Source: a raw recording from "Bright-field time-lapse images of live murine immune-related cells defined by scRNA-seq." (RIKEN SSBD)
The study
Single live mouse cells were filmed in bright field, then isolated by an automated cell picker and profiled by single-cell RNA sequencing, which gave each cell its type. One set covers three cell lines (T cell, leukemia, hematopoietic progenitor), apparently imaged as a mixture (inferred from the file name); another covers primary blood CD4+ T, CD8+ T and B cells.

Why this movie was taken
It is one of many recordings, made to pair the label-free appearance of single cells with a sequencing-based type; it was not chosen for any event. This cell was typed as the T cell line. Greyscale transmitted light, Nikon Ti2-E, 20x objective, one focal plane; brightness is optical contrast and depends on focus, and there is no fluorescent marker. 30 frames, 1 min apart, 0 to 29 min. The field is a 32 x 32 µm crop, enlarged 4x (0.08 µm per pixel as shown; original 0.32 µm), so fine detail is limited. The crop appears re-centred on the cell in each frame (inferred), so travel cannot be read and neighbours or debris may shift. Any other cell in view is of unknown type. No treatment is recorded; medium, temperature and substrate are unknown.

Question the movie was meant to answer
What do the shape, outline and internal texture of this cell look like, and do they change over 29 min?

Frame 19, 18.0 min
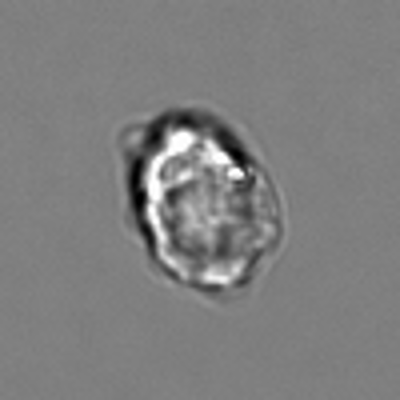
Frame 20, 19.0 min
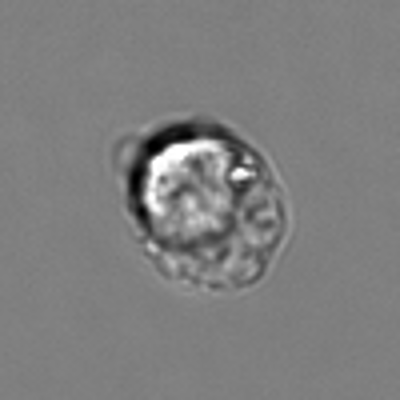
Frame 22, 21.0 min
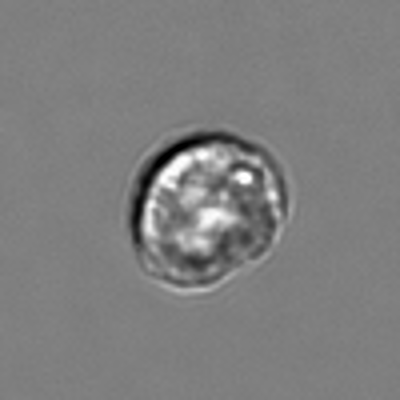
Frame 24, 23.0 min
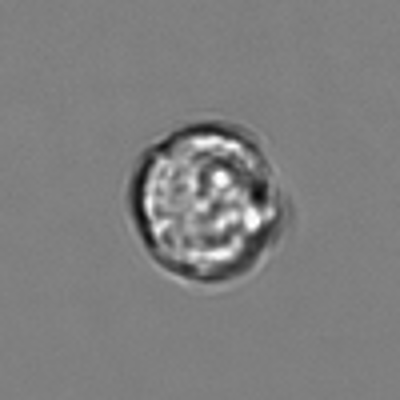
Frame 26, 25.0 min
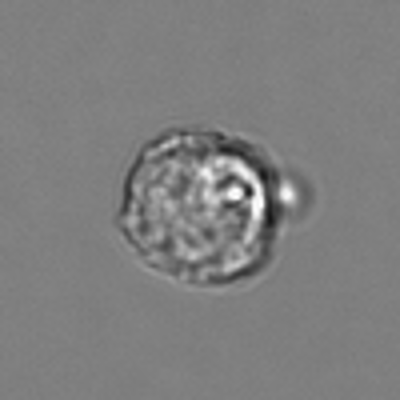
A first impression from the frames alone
The inclusion barely moves while the tail pole changes sides: rigid roll or pole sliding over the cell?. Frames: the tail attachments go from the upper-left flank at 19 min to the opposite right-hand flank at 25 min, but the probable inclusion stays in the same right-hand region and moves only a few micrometres. A simple half-turn taking the tail along that path should, by my rough geometry, carry a flank inclusion further round than is seen. Inference: the inclusion may lie near the rotation axis, the bright spot after 22 min may be a different granule, the contents may lag behind the cortex, or cortical flow may have carried the pole over the surface. Established knowledge: lymphocytes can move cross-linked surface components to one pole by capping and can repolarise. Sliding would mean a polarity change rather than a tumble, so the summary's roll should stay open.

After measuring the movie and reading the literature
Tail swaps sides; inside spot barely shifts
In one film, a T-cell-line cell's tail went from its left side to its right in about six minutes while a dense spot inside ended up only about 1.4 micrometres away, and our tests could not tell whether the whole cell tumbled or the tail slid over it.

The deciding test, depth imaging with surface beads and a nuclear label, cannot be run on this film, and the tests that can be run do not separate a tumble from a sliding tail.

What is seen, in 1 cell and 1 event: the cell is elongated, with a tail pole marked by a small sphere and a stalked knob, and carries one dense inclusion. The tail points upper left (145°) at 19 min, has no visible attachment outside the outline at 20-24 min, and points right (11°) at 25 min. The inclusion stays in the right half and ends 1.4 µm from where it began, after straying inwards. At 22-24 min rival spots make its identity insecure.

Does this conflict with the cell rolling over? For a half-turn with the tail in the image plane, yes: it misses by about 4.5 µm. An oblique rotation removes the conflict, fitting inclusion and tail with 0.45 µm RMS, within my estimated 0.6 µm error. So the inclusion does not require sliding. But the fit is no proof of rolling. When outline area is fitted too, RMS rises to 0.78 µm, and 10 of 20 simulated stationary inclusions and 15 of 20 random walks fit as well as the data. Tilts below 15° with near end-on passage also fit poorly.

Two other measurements bear on it. Outline area dips from 158 to 137 µm² and recovers to 161, between the predictions for an end-on elongated cell (129) and a rounded one (150), nearer the first at 3 of 3 thresholds. This favours tumbling modestly; focus and a flattened shape could contribute. And the inclusion is a poor landmark: with the tail visible, it moved 3.6 µm along the tail axis in the first 9 min, as much as during the crossing, though tilt could enter both.

Texture matching gave 6 of 13 patches moving right by about 1.0 µm at 19-20 min, but nothing consistent afterwards, and it failed its positive control.

The event recurs in 0 of 5 other movies. In plate14_46, same cell line, a granule circles about 124° in 12 min in an almost unchanging outline, so movement of contents or of whole cells is not peculiar to this film.

The record has no paper and one search found none. The nearest paper opened, on stable uropod caps in T cells (PMC3131241), does not show this; what remains new is one unlabelled example of unknown cause.

Judgement: oblique tumble with a loosely held inclusion, about 55%; sliding pole, about 20%; the rest a mixture or a new tail. The first reader was right to leave it open, but the inclusion is not evidence for sliding.

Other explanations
1. Tail pole slides over the surface (cortical flow, capping, repolarisation) while contents stay: about 20%. For: net inclusion movement 1.4 µm; 10 of 20 simulations of it match the rotation fit as well as the data do. Against: a stationary inclusion misses the path by RMS 0.97 µm (chi2 18.3 with 2 parameters against 4.0 with 7), and the area dip is nearer end-on than rounding, only modestly. Not excluded. 
2. Mixture, cell turns and contents lag or stir: about 18%. For: with the tail in view, the inclusion's position along the tail axis went from +1.7 to -1.9 µm at 0-9 min, as large as the change at 19-25 min (-1.1 to +2.4 µm), so it is a poor body-fixed landmark. Tilt could account for part of either change. 
3. Old tail withdrawn, new tail made on the right: about 7%. For: no attachment seen outside the outline for 5 frames. Against: the same sphere-and-knob pattern returns. 
4. Inclusion swapped with another granule at 22-24 min: about 30% as an add-on to any of the above. With the dark patch instead, rigid RMS is 0.65 and stationary 0.81 µm: not decisive. 
5. Half-turn with the tail in the image plane: rejected for this event; it misses the inclusion by about 4.5 µm. So the first reader's rough geometry is right for that case only.

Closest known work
Nearest opened: PMC3131241 (passages): chemokine-stimulated human T cells, including in suspension, form very stable uropod caps of flotillin (mobile fraction 0.06). Same: a rear-pole cap in T cells. Differs: molecular label, no pole crossing or granule tracking seen in the passages read. Left as new: only a single unlabelled film of a tail pole changing sides, cause unknown. 
PMC12849310 (passages): detached Dictyostelium cells show cortical retrograde flow while attached beads do not move. Differs: organism, no tail; it argues mildly that cortical flow alone need not carry attached particles. 
PMC13503823 (passages): endo-lysosomes gather at the uropod of polarised mouse T cells. Differs: here one inclusion of unknown nature drifts along the tail axis. 
PMC6187528 (abstract only): rotation axis and rate of single cells from one camera by optical flow; there rotation is driven by an electric field.

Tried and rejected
Blob detection with scikit-image returned no output twice; replaced by a scipy local-maximum filter and seeds placed by eye. In-plane half-turn: 4.5 µm miss. Dropping 22-24 min leaves rigid RMS 0.48 µm; the alternative identity gives 0.65 µm. Joint fit with area: RMS 0.78 µm, and simulations show no power, so the good fit of a check is not used as proof. Patch matching of texture: at most 6 of 13 patches above null in any step at 19-25 min, 0 of 13 at 24-25 min, and it fails its positive control. Central bright patches at 20-23 min may be attachments seen through the cell, or lensing or nucleus; not used.

